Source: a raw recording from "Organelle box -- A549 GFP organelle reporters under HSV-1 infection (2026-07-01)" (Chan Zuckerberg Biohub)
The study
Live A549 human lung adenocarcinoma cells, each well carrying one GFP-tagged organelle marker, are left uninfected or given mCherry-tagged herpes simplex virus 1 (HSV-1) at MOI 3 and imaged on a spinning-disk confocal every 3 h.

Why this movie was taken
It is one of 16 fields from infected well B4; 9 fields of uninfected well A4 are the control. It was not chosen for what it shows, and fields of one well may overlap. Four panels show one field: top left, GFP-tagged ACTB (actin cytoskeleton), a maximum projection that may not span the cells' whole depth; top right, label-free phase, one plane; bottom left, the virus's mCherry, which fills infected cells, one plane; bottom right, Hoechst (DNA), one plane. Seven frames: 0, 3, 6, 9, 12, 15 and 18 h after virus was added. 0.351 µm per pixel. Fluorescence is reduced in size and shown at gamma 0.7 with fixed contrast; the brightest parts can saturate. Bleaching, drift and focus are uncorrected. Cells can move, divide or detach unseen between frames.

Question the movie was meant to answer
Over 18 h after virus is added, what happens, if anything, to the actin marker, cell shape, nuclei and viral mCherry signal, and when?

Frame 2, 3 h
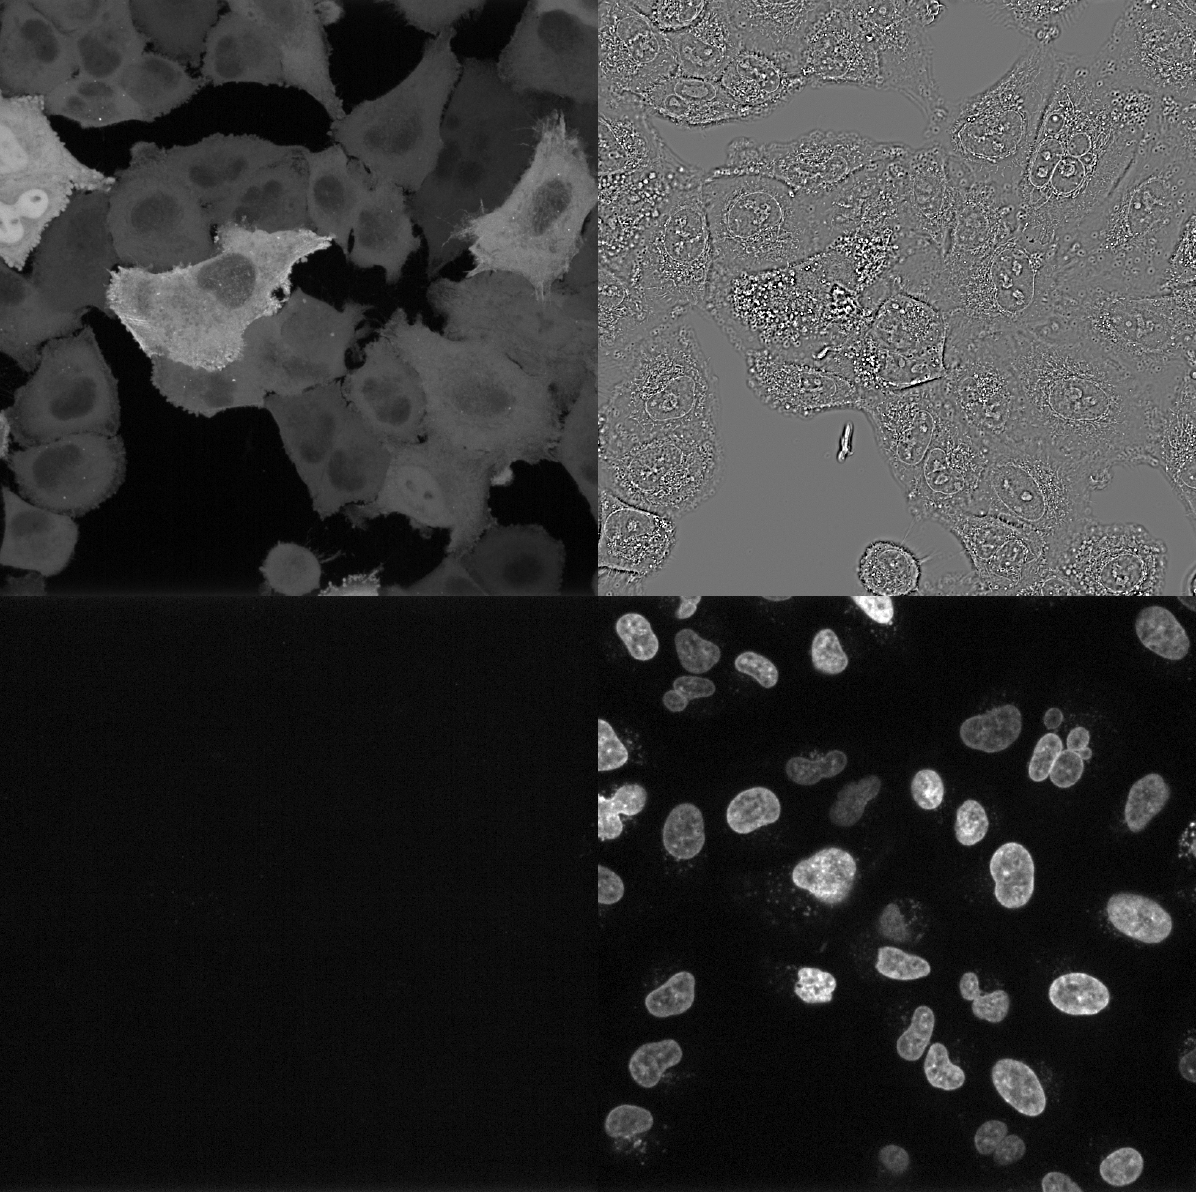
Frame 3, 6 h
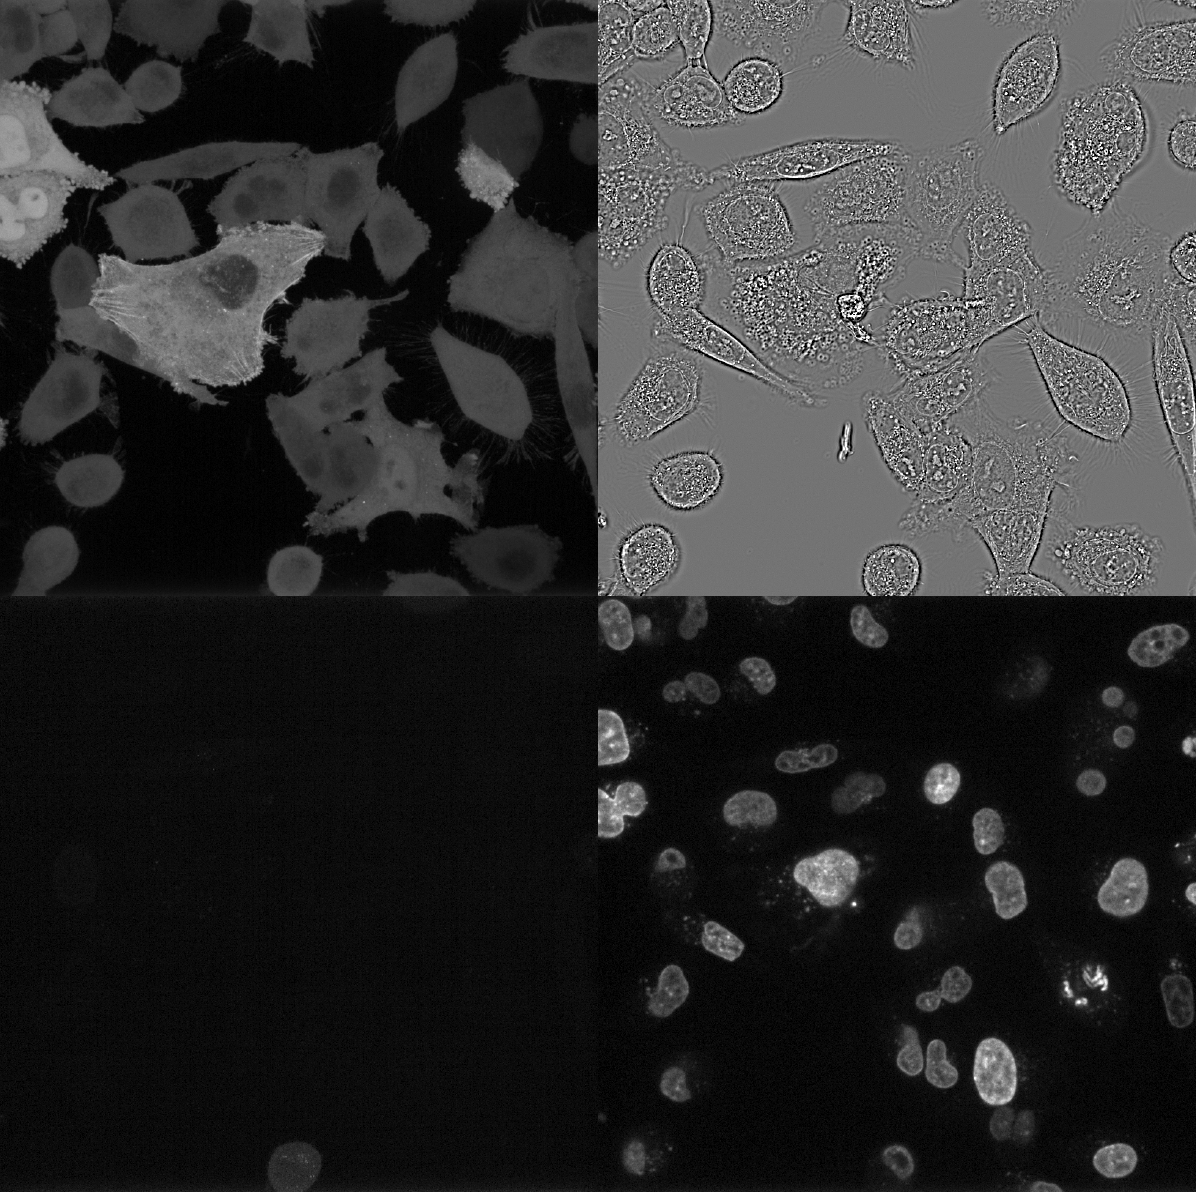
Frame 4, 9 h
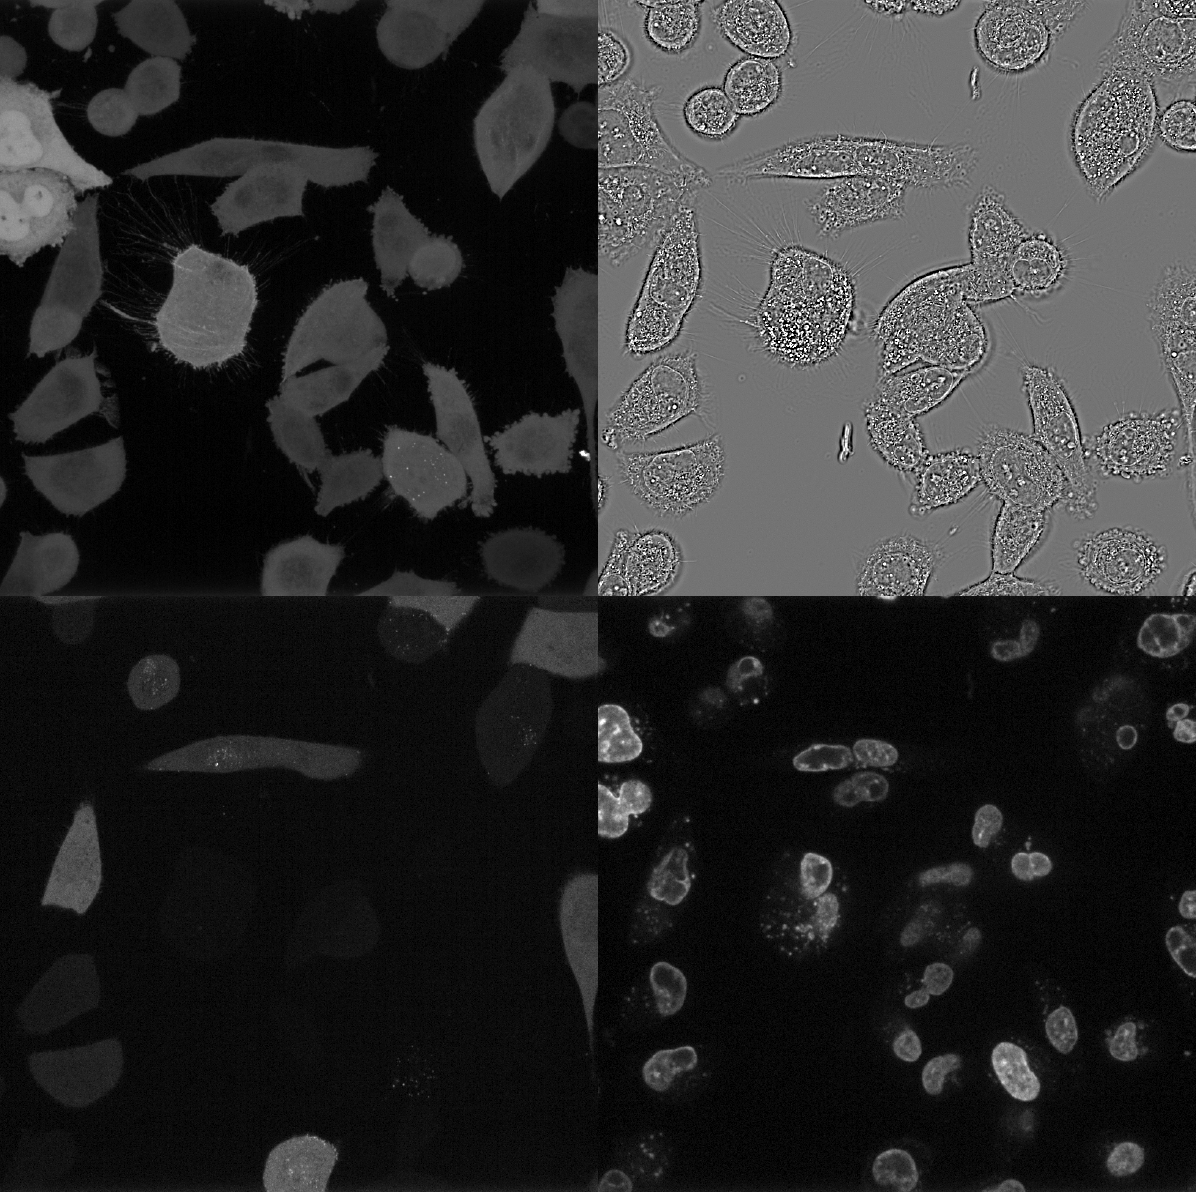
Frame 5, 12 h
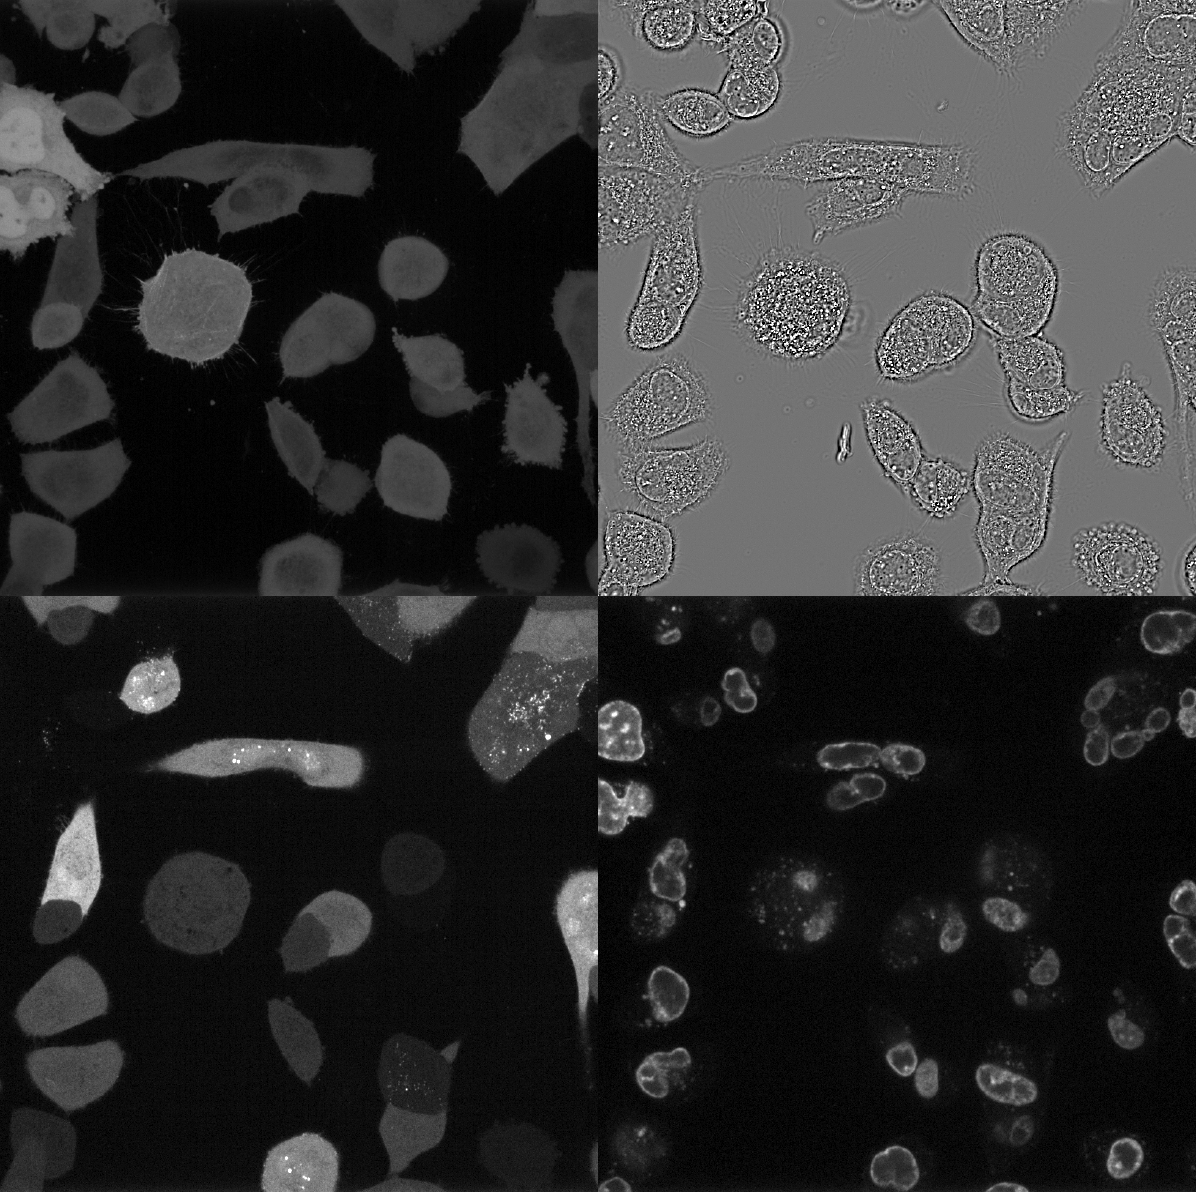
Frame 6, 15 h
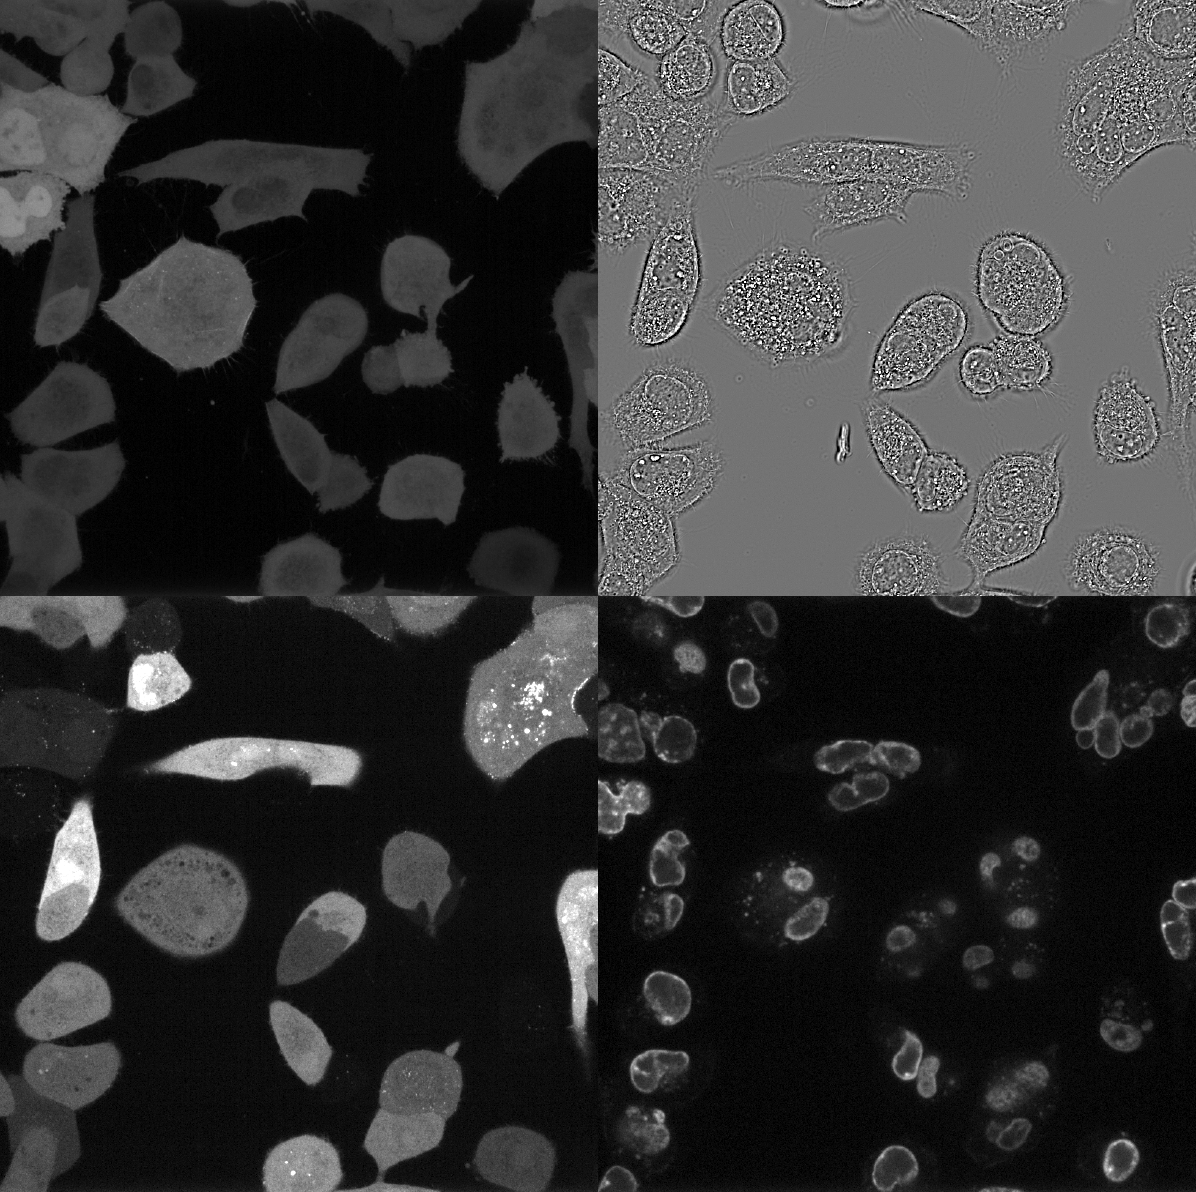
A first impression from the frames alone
Cells lose spreading hours before clear reporter signal, then some rebuild it while viral protein keeps rising. Seen: between 3 and 6 h many cells round up or become spindle-shaped, and cover falls from about 77% to 57%, with only one clearly mCherry-positive cell. The central cell falls from about 2,900 µm² (6 h) to 1,100 (9 h), stays near 1,200 (12 h), then re-extends to 1,600 (15 h) and 1,900 (18 h) as its mCherry climbs. Uninfected fields only spread. Known: HSV-1 causes rounding, and pUL7–pUL51 is reported to stabilise focal adhesions in infected cells. Inference: an early entry, tegument or immediate-early signal may release adhesions transiently, with a later viral or host programme restoring them. Reporter maturation delay could account for part of the lag but not for the respreading. Fusion with a neighbour could add area in this one cell.

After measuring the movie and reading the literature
Some herpes-infected cells round up, then partly re-spread
Lung cancer cells given herpes simplex virus shrink and round up 3 to 9 hours later, mostly before the virus's red reporter is visible, and 8 of 23 rounded cells followed in one well clearly flattened out again by 18 hours while the red signal rose.

What could not be tested comes first. There is one infected well, no inactivated-virus control, no immediate-early reporter and no adhesion marker. Cause and mechanism are therefore inferred.

A549 cells given mCherry-tagged HSV-1 lose most spread area between 3 and 9 h. Main-field GFP-actin cover is about 75% at 0-3 h, 52% at 6 h, about 40% at 9-12 h and 43% at 15-18 h. The median cell has no mCherry above its starting offset at 6 h; one cell is clear and a few are faint. Three other infected fields repeat this, and two uninfected fields only gain cover.

Re-spreading is real but partial. By one rule applied to every frame, rounded objects in the four infected fields number 0, 0, 8, 23, 11, 8 and 6 from 0 to 18 h, against at most 1 in two control fields. Of the 23 round at 9 h, scored by eye and unblinded, 8 are clearly spread through 18 h, 8 are modest or confused by contact, 2 are transient, 4 fail or are lost, and 1 was in mitosis at 6 h. At least 2 cells move the other way late. None of the 8 is in the main field.

The first reader's central cell is measured correctly: about 2,800-2,970 µm² at 6 h, 1,100 at 9 h, 1,650 at 15 h and near 1,970 at 18 h. It shows one nucleus at 6 h and two afterwards, so fusion or overlap probably accompanied its contraction; nuclear number is stable while it re-spreads. An isolated one-nucleus cell in B_4_0 is cleaner: 659, 286, 266, 473, 496, 477 µm² from 3 to 18 h, with mCherry at baseline at 6 h and strong by 12 h.

The GFP panel is a maximum projection, so a cell's outline is its widest extent. That can misstate adhesion area, but phase outlines and single-plane mCherry masks also grow, and scaling the threshold to dimming changes little. Frames 3 h apart could hide mitosis or swaps of identity.

Most loss falls after entry, so release by entry or tegument is not favoured. Immediate-early and early genes are expected to be active by then, which the reporter need not show. pUL7-pUL51 is untested; its known role is to slow rounding. The nearest paper opened, PMC7948757, places rounding at late gC onset. Early rounding with late flattening is on record for vaccinia. What is left as new is partial re-spreading in a minority of HSV-1-infected A549 cells.

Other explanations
1. Fusion or overlap adds the area (15% as the main cause). For: the central cell gains a nucleus at 6-9 h; #4 has several lobes; merging objects also lowers rounded counts. Against: central nuclear number is constant from 9 to 18 h; 7 of the 8 clear cells show no second nucleus in the plane imaged; one is isolated throughout.
2. Inoculum, medium or handling effect, not viral genes (12%). For: one infected well, no matched stock control, synchronous. Against: onset mostly 3-9 h, followed by Hoechst rims and mCherry.
3. Regression to the mean, because cells were picked when round (5% as full explanation). For: two or more cells round up late. Against: the total of rounded objects falls 23, 11, 8, 6 by the same rule in every frame.
4. Mitotic rounding and exit. It explains 1 of 23 (mitotic figure at 6 h); others show none, but 3 h gaps can hide one.
5. Projection, focus or threshold artefact (3%).
6. pUL7-pUL51 restores adhesion: untested; its published role is to slow rounding.

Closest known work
Nearest: PMC7948757 (opened, passages only). HSV-1 ICP0/gC two-colour reporter, MOI 3, fibroblasts: cells start to round at stage 3 when late gC-mCherry appears and are rounded at stage 4. Same: rounding with an immediate-early signal already present. Different: rounding coincides with the late reporter, imaging is at 3.5-9.5 h, and no re-spreading appears in the passages read.
PMC6249643 (opened, passages): HSV-1-GFP cytopathic effect from 8-10 h in HeLa; cites earlier work that vaccinia-infected cells round early and flatten late, the same kind of sequence in another virus.
PMC5215335 (opened, passages): pUL7-pUL51 at focal adhesions; loss makes infected cells round faster. No re-spreading in the passages.
PMC5676043 (opened, passages) and PMC8310316 (opened, passages): single-cell HSV-1 time-lapse; no re-spreading in the passages.
Left as new: partial re-spreading of a subset of HSV-1-infected A549 cells at 9-18 h.

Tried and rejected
Went against or limited the reading: the main field contributes none of the 8 clear cells and its rounded count does not fall by 12 h; 14 of 23 cells are ambiguous, transient or negative and 1 is mitotic; at least 2 cells rounded late; B_4_7 cover slips back by 18 h; the first reader's central cell is binucleate from 9 h. At 6 h, mCherry does not separate small rounded from flatter components. Automatic component tracking lost most cells, and several masks merged with neighbours and were discarded. Objects in the rounded count can contain several touching cells, so the denominators are not cell numbers. Nuclear-blob counts (main 32 at 9 h, 29 at 18 h) give no sign of cell entry but miss out-of-plane nuclei. One script stopped on an empty control frame and was rerun. Ten searches covered titles and abstracts only.

